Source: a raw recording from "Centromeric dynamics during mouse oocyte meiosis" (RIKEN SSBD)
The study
The collection holds confocal time-lapses of mouse oocytes in meiosis, on SUMO, PIAS ligases, Sgo2 and PP2A at centromeres, and on centromeric cohesion. Other movies in this group show oocytes expressing a dominant-negative PIAS1 (C350S) or a PIAS1-CENP-C fusion.

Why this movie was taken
It is one of several recordings of oocytes expressing mNeonGreen-CENP-C, without PIAS1; they may serve as the comparison for the PIAS1 movies, but the record does not say so. Green is mNeonGreen-CENP-C, a centromere protein; magenta is H2B-mCherry (chromosomes). Single fluorescence panel, a maximum projection of 10 planes 2.7 µm apart, so depth is lost and overlapping chromosomes can merge. 43 frames about 20.1 min apart, 0 to 842.3 min from the start of recording; the meiotic stage at the first frame is not recorded. Scale 0.068 µm per pixel, field about 30 µm. 22 frames are missing and black. Jumps of the whole field are probably microscope re-centring. Smoothed, gamma 0.8, one fixed contrast per channel; bleaching is uncorrected, so brightness over time needs care. No treatment time is given.

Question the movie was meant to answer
Not stated; probably, how do centromeres and chromosomes behave over time during meiosis in an oocyte expressing this fusion? It was not chosen for what it shows and may be uneventful.

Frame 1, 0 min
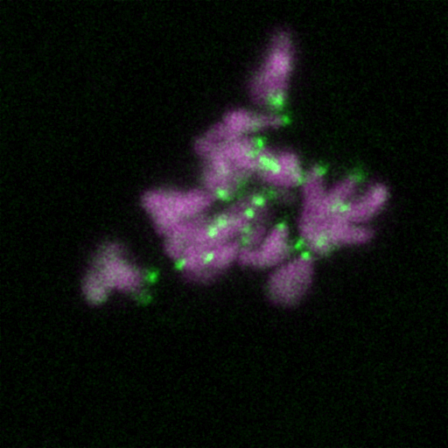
This is a mouse oocyte carrying out meiosis, in which two successive divisions must halve the chromosome set. H2B-mCherry marks the chromatin, and mNeonGreen-CENP-C marks the inner kinetochore, where CENP-C links centromeric chromatin to the microtubule-binding machinery. Mouse chromosomes are telocentric, so each centromere lies near one chromosome end. In meiosis I, paired sister kinetochores normally act as one unit, chiasmata and arm cohesion hold homologues together, and shugoshin 2 with PP2A protects centromeric cohesion until meiosis II. The recording can show whether centromeres become aligned and separate in order when this fusion is expressed without PIAS1.

The oocyte is now in a condensed but unaligned state. Its chromosomes have resolved into thick, blunt arms with CENP-C foci at many of their ends, and no metaphase plate has formed. Many centromeres point toward the middle of the group while arms extend outward, and two chromosome masses lie apart from the rest, each with CENP-C at the end facing or flanking the group. This fits prometaphase, probably of meiosis I, with spindle microtubules still gathering the chromosomes, but the spindle is unlabelled. Some foci lie in pairs, yet the projection cannot settle whether these are sister or homologous centromeres, so meiosis II is not excluded.

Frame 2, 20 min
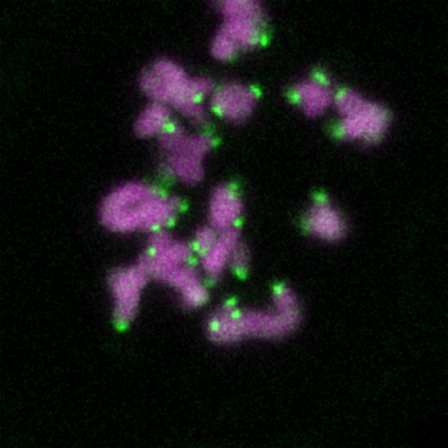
The chromosome group has opened out, and the oocyte is probably sorting its chromosomes over the surface of a growing spindle. The crowded mass has broken into smaller bodies spread around a nearly chromatin-free interior, with many CENP-C foci on the side facing that space or a neighbouring gap. In other studies of mouse oocytes, microtubules push early-prometaphase chromosomes outward and arrange them as a belt around the spindle before stable end-on attachment. That would explain this spread, although the unlabelled spindle and the 20-min gap leave the forces and individual paths unseen.

Several compact bodies now carry two well-separated CENP-C foci at opposite sides or corners, and a long bent one has foci near both ends. These look like bivalents, each focus being the fused sister centromeres of one homologue, so meiosis I is now more likely, though overlap could mimic some of them. There is no plate, and nothing suggests that homologues have separated: this is dispersal, not anaphase.

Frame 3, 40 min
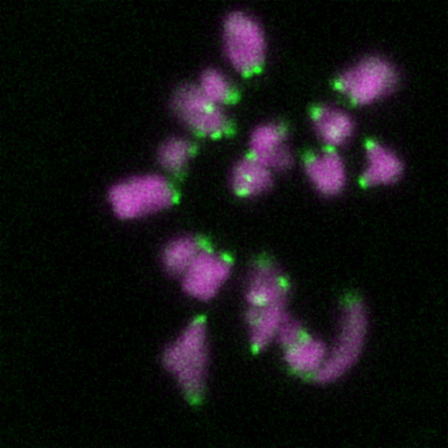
The oocyte's chromosomes have become more individual and are still unaligned, with most centromeres now turned inward and the arms outward. Around the edge of the group, several compact bodies carry two CENP-C foci on their inner face, with the bulk of their H2B-labelled chromatin behind. This strengthens the prometaphase-belt reading: centromeres probably lie against the sides of the unlabelled spindle while arms are pushed away from it. The bodies near the middle may lie above or below that spindle, since depth is lost.

Foci about 2.5 µm apart at two corners of one body, and about 5 µm apart on the triangular body at the group's lower edge, suit homologous centromeres of a bivalent better than sisters, further favouring meiosis I. Most such pairs face the same way, so stable biorientation is probably not yet established. The triangular bivalent may be under opposing pulls, but its shape alone cannot show this.

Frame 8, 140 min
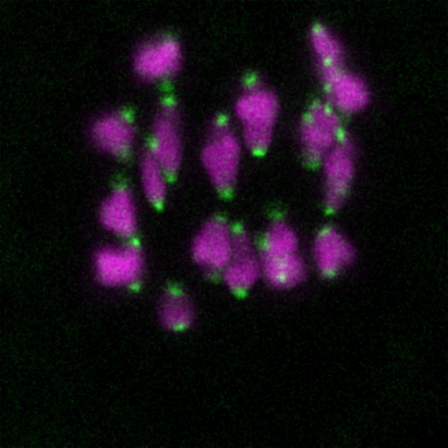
The oocyte has built a shared spindle axis, and many of its chromosomes are now under opposing pulls. During the unseen 100 min, inward-facing CENP-C pairs have largely given way to foci at opposite ends of single chromatin bodies, nearly all along one direction. Several central bodies taper toward both foci, 4–5 µm apart, as expected when microtubules from opposite poles pull homologous centromeres while chiasmata hold the bivalent together. About 18 bodies can be distinguished, close to the mouse's 20 bivalents given overlap, so this is very probably meiosis I.

Orientation has outpaced alignment: bivalents remain spread over about 20 µm along the axis, with no plate. Some at the sides keep closer foci, about 2.5–3 µm apart, on their inward flank with arms bulging outward, probably still with weak or lateral attachments. In other studies of mouse oocytes, stable end-on attachment takes hours of correction, so this could be normal progress. No homologues have visibly separated.

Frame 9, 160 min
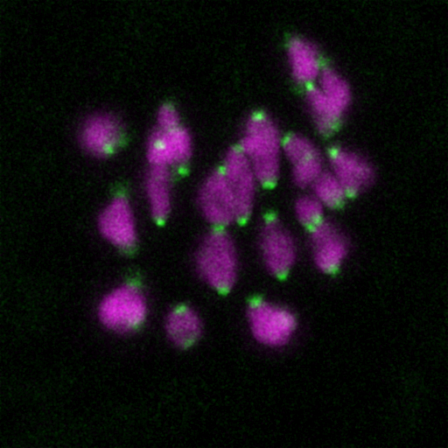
The oocyte is still in prometaphase I, keeping most bivalents oriented but not gathering them into a plate. Several central bivalents remain stretched, with CENP-C at both tips about 4–5 µm apart, so opposing pulls on homologous centromeres have probably persisted while chiasmata hold.

Position is less settled than orientation. The large, H2B-rich body near the upper left has probably moved inward and now overlaps slender neighbours, while two bodies at the lower edge appear to have moved about 3 µm or more outward, away from the chromosomes above them. Gains and losses cancel: the group still spans roughly 20 µm along the axis. The crowded right flank holds tilted pairs, suggesting that some attachments there are still being rearranged. Such two-way movement fits unequal or unstable microtubule attachments, although 20-min gaps make identities uncertain and the spindle is unseen. No bivalent has clearly split, so the scatter is not evidence of anaphase.

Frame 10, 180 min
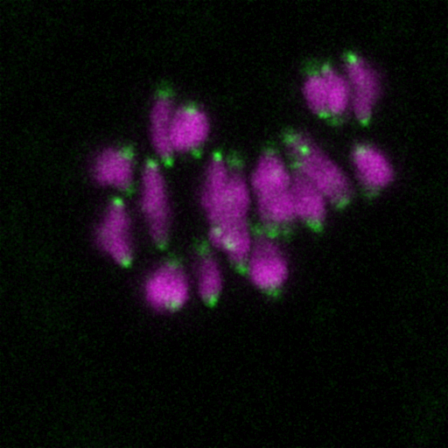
The oocyte has begun gathering its oriented bivalents toward a common equator, so congression is now making net progress. The chromosome group has shortened from about 20 to about 17 µm along the spindle axis while staying roughly 20 µm wide, a change in shape that re-centring of the field cannot produce. Much of the gain is at the lower edge, where bivalents have closed on those above, reversing the outward movement of the previous interval.

Orientation has also improved. Slender bivalents still carry CENP-C at both tips, about 4–5.5 µm apart, and the bulky body at the lower right, if it is the same one, now shows foci at opposite ends instead of one clear focus at a corner. It has probably gained opposed attachments, though rotation in depth could also reveal the second focus. Three bivalents at the upper right remain well off the equator despite axial foci, so biorientation alone has not centred them. This is still prometaphase I, with no visible homologue separation.

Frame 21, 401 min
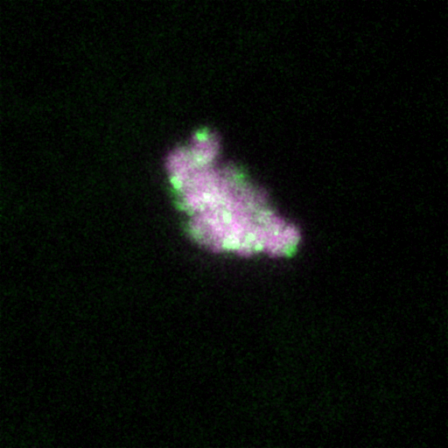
The oocyte has very probably passed through anaphase I during the unseen 220 min, and one set of its chromosomes is now packed into a compact, telophase-like mass. H2B marks a body of only about 10.5 × 5 µm in place of bivalents spread over roughly 20 × 17 µm, and it holds about 60% of the earlier H2B signal, though a projection makes that share rough. In a sibling oocyte expressing the same fusion, homologues can be seen separating, and about 40 min later a single set forms a mass of the same size and appearance; bivalent groups in the siblings stay broader. No partner set is in view here, so segregation is still inferred. The brightest CENP-C foci favour one long face, as expected if centromeres led the set toward a pole.

CENP-C has also spread over the chromatin. Its diffuse signal rose about sixfold relative to H2B since 180 min, whereas chromosome overlap should raise both signals together. The sibling shows a similar rise in its separating sets, so the fusion probably binds chromatin outside centromeres for a short time around anaphase and telophase. A weaker haze at 0–40 min had faded by 140 min. Falling Cdk1 activity could permit this binding, but that is a guess.

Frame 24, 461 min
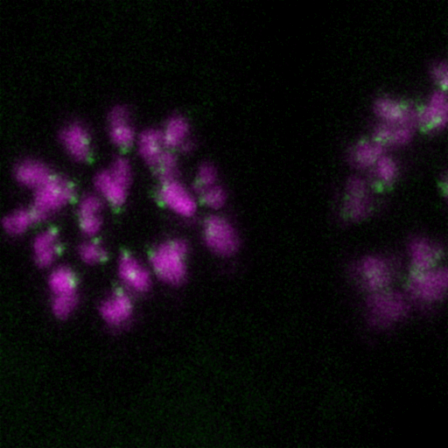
The oocyte has released its chromosomes from the compact mass and is probably in early prometaphase II. Two chromatin groups now lie about 7 µm apart, one cut off by the field edge. Faint cytoplasmic signal shows two cell bodies in contact, with dark notches where they meet and one group in each. A neighbouring oocyte would normally be held apart by its zona, so the groups are probably the egg and first polar body sets separated at anaphase I. Which is which remains open.

The nearly complete group has about 18–20 separate bodies, most with CENP-C at one inward-facing end. Several carry two foci only about 1–1.5 µm apart, as expected for sister centromeres of a dyad, unlike the 4–5 µm pairs of stretched bivalents. A V-shaped body with CENP-C at its tip suits sister arms freed by cohesin cleavage but held at protected centromeres, although overlap could mimic it. No plate or axial stretching is evident, so biorientation has probably not begun. In other mouse oocytes, chromosomes individualise again about 80 min after anaphase I onset (PMC6680117), which fits this 60-min step from a compact mass.

Diffuse CENP-C has fallen about fivefold relative to H2B, so its spread over the chromatin at 401 min was brief. Unpacking alone is a poor explanation, because in a sibling oocyte the haze fades while the chromatin is still compact.

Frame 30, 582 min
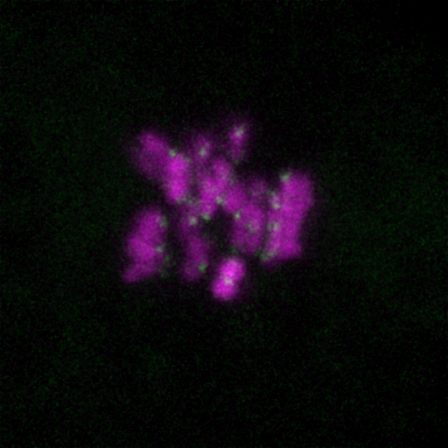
The oocyte is keeping its dyads condensed and drawing them closer together, but it has not yet built a metaphase II plate. The group has contracted from about 16 × 15 to 13 × 12 µm. It became an oblong about 16 µm long at 501–521 min, about 9–10 µm wide by the end, but was round again by 541 min. Rotation or passing rearrangement could explain that, so it was not lasting congression.

Centromeres still mostly face inward. Rows of CENP-C foci line the inner faces of the left and right chromatin masses, with arms outward. Dyads probably lie along the sides of an unlabelled spindle, their attachments not yet bioriented. Anaphase II centromeres should lead outward, so this pattern argues against sister separation.

The second set also resolved into bodies with CENP-C near one end, supporting a dyad set from meiosis I. The gap between sets widened from about 7 to 15–16 µm by 521 min, then held until 541 min; the second set is now outside the field. At 541 min the faint cytoplasm of the followed cell had a rounded edge, with the second set in a separate body pressed against it, as expected of a polar body and its egg. The widening therefore probably reflects movement within or between these two cells, such as a shift of the polar body over the surface.

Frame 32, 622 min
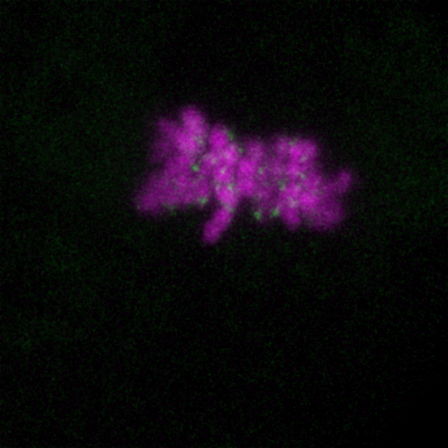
The oocyte is probably drawing its dyads toward a metaphase II equator, though the plate is still loose. Over 40 min the open, roughly round group has closed into an almost continuous band about 14–15 µm long and mostly 5–8 µm thick, and the central chromatin-free space has largely filled. Growing opposed pulls on sister kinetochores could gather dyads this way. However, the group was similarly oblong near 521 min and became round again, so tilting of a chromosome belt into side view remains possible.

Centromere arrangement gives partial support. CENP-C foci no longer form two clear inward-facing rows; many now lie within the band, with others along its edges. Sister pairs cannot be consistently traced across its short axis, so biorientation is unproven. One arm projects from the lower edge with a focus near its base, suggesting that its centromere is near the equator while the arm hangs free. No separating sister sets are visible, so nothing indicates anaphase II.

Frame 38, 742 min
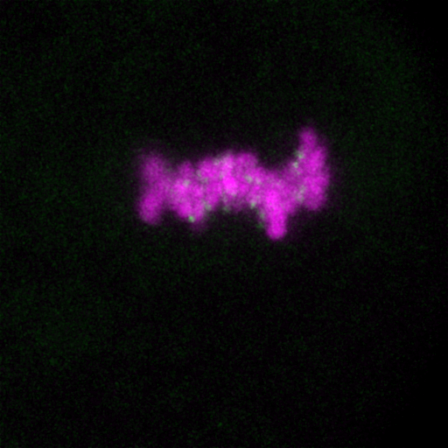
The oocyte has probably brought most of its dyads to a metaphase II equator, though not smoothly. The band loosened near 682 min, when a gap opened through its middle and arms splayed to about 9 µm across, then closed again by 722 min. It is now about 13 µm long and only about 4 µm thick through the centre, against about 6 µm typically at 622 min. Unlike the brief oblong near 521 min, a band has lasted two hours while its tilt changed, which favours real congression over a passing side view. The changing tilt probably reflects rotation of the spindle or oocyte.

Alignment is slow and incomplete. In other mouse oocytes, prometaphase II congression takes about 70 ± 20 min (PMC6680117), but here about 280 min have passed since separate dyads were visible. Chromatin at both ends still flares along the presumed spindle axis, and one arm projects from the lower edge. At the right end, CENP-C foci face inward with chromatin outside. Sister pairs are still not resolved, so biorientation is unproven. No sister sets are separating; mouse eggs normally arrest at metaphase II until fertilisation.

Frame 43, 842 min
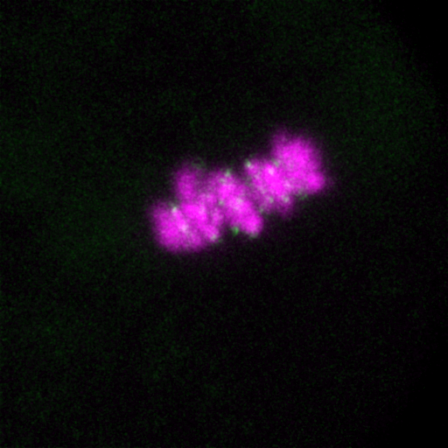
The oocyte is holding its dyads near a metaphase II equator and has drawn in most of the stragglers at the ends. At 762 min the band loosened again: one end splayed to almost 8 µm along the presumed spindle axis, and at the other CENP-C foci faced inward with arms outside. By 802 min these flares had mostly retracted. The band is now about 12–13 µm long and 4–5 µm thick almost throughout. Attachments at the edges may have been corrected, since in other mouse oocytes Aurora B/C at kinetochores helps return dyads that lose alignment (PMC11442388). The band's tilt also swung by about 20° in each direction, so rotation of the spindle or oocyte may have changed which arms were seen from the side.

Many chromatin bodies now lie across the band, with CENP-C foci along both edges and inside it. This suits a shared spindle axis, but foci on opposite edges are about 3–4 µm apart, and sister centromeres at metaphase II are normally about 1.6 µm apart (PMC6680117), so most are probably not partners. Biorientation remains unproven, and isolated early sister separation cannot be excluded. Without any general anaphase II, the recording ends in a state consistent with metaphase II arrest.

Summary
The oocyte halves its chromosome set by linking centromeres, through CENP-C and the outer kinetochore, to spindle microtubules while cohesion resists the pull. From 0 to 40 min, its condensed chromosomes spread apart with most centromeres turned inward, as in early prometaphase I. By 140 min, about 18 bodies, probably bivalents, were resolved, many stretched between CENP-C foci 4–5 µm apart along a shared axis. They remained scattered until 180 min, when the group began to shorten along that axis. Metaphase I and anaphase I were not seen. At 401 min the chromatin formed one compact mass, matching a sibling oocyte's separated set at telophase I, and CENP-C briefly spread over it. At 461 min two groups lay in two touching cell bodies, one group with 18–20 chromosomes and some foci only 1–1.5 µm apart. Homologues had therefore very probably separated between 180 and 401 min. The dyads faced centromeres inward until about 582 min, formed a loose band by 622 min, and, after reopening twice, held a 4–5 µm thick band at 842 min, consistent with metaphase II arrest.

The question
The movie answers the probable question partly. The frames at 140–180 min show that centromeres in an oocyte expressing this fusion can take up opposed positions before bivalents congress. The frames at 401 and 461 min strongly support, but do not show, homologue separation; the second chromatin group is probably the other product of meiosis I, since the two cell bodies touch. Which is the egg is not certain: the visible edge of the followed cell curves with a radius of about 20–22 µm, tighter than expected for a whole mouse egg, so the plate may lie under a cap of cortex or in the smaller product. The frames from 582 to 842 min show dyads gathering into a band without general sister separation, so centromeric cohesion probably persists. Metaphase I alignment, anaphase timing and segregation accuracy cannot be judged, and sister biorientation is unproven. Of two sibling oocytes with the same fusion, one also divided by about 360 min and one stayed in meiosis I beyond 860 min, so timing varies widely. No PIAS1 movie was compared, so any PIAS1 effect cannot be assessed.

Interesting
1. Bivalents were stretched at 140–160 min while still spread over about 20 µm, and two sibling oocytes did the same. In published work, spindle elongation stretches bivalents before they align (PMC12457643), so opposed attachment may precede balanced positioning forces. I am fairly sure of the order, less of the cause. Label microtubules, image faster in three dimensions, and test cold-stable attachments.

2. The metaphase II band loosened near 682 and 762 min, then closed, and forming a thin band took far longer than the published 70 ± 20 min for congression (PMC6680117). Attachments may have been undergoing correction, or rotation may have changed the view; my confidence is moderate. Track sister centromeres with a spindle marker, and partially inhibit Aurora B/C to see whether reopening changes.

3. CENP-C behaved in two ways. Its foci at 582–842 min were about 35% as bright as at 140–180 min. The sibling that stayed in meiosis I kept about 70% over a similar time, so fading plus the splitting of fused sister foci is enough to explain this, and less CENP-C per centromere need not be invoked. Its diffuse signal on chromatin, by contrast, rose about sixfold relative to H2B at 401 min and was gone by 461 min; a sibling repeated this around anaphase. I am fairly confident that this pulse is real, but its cause is a guess. Compare with a non-centromeric mNeonGreen control and with endogenous CENP-C in fixed telophase I oocytes, and block the fall in Cdk1 activity.

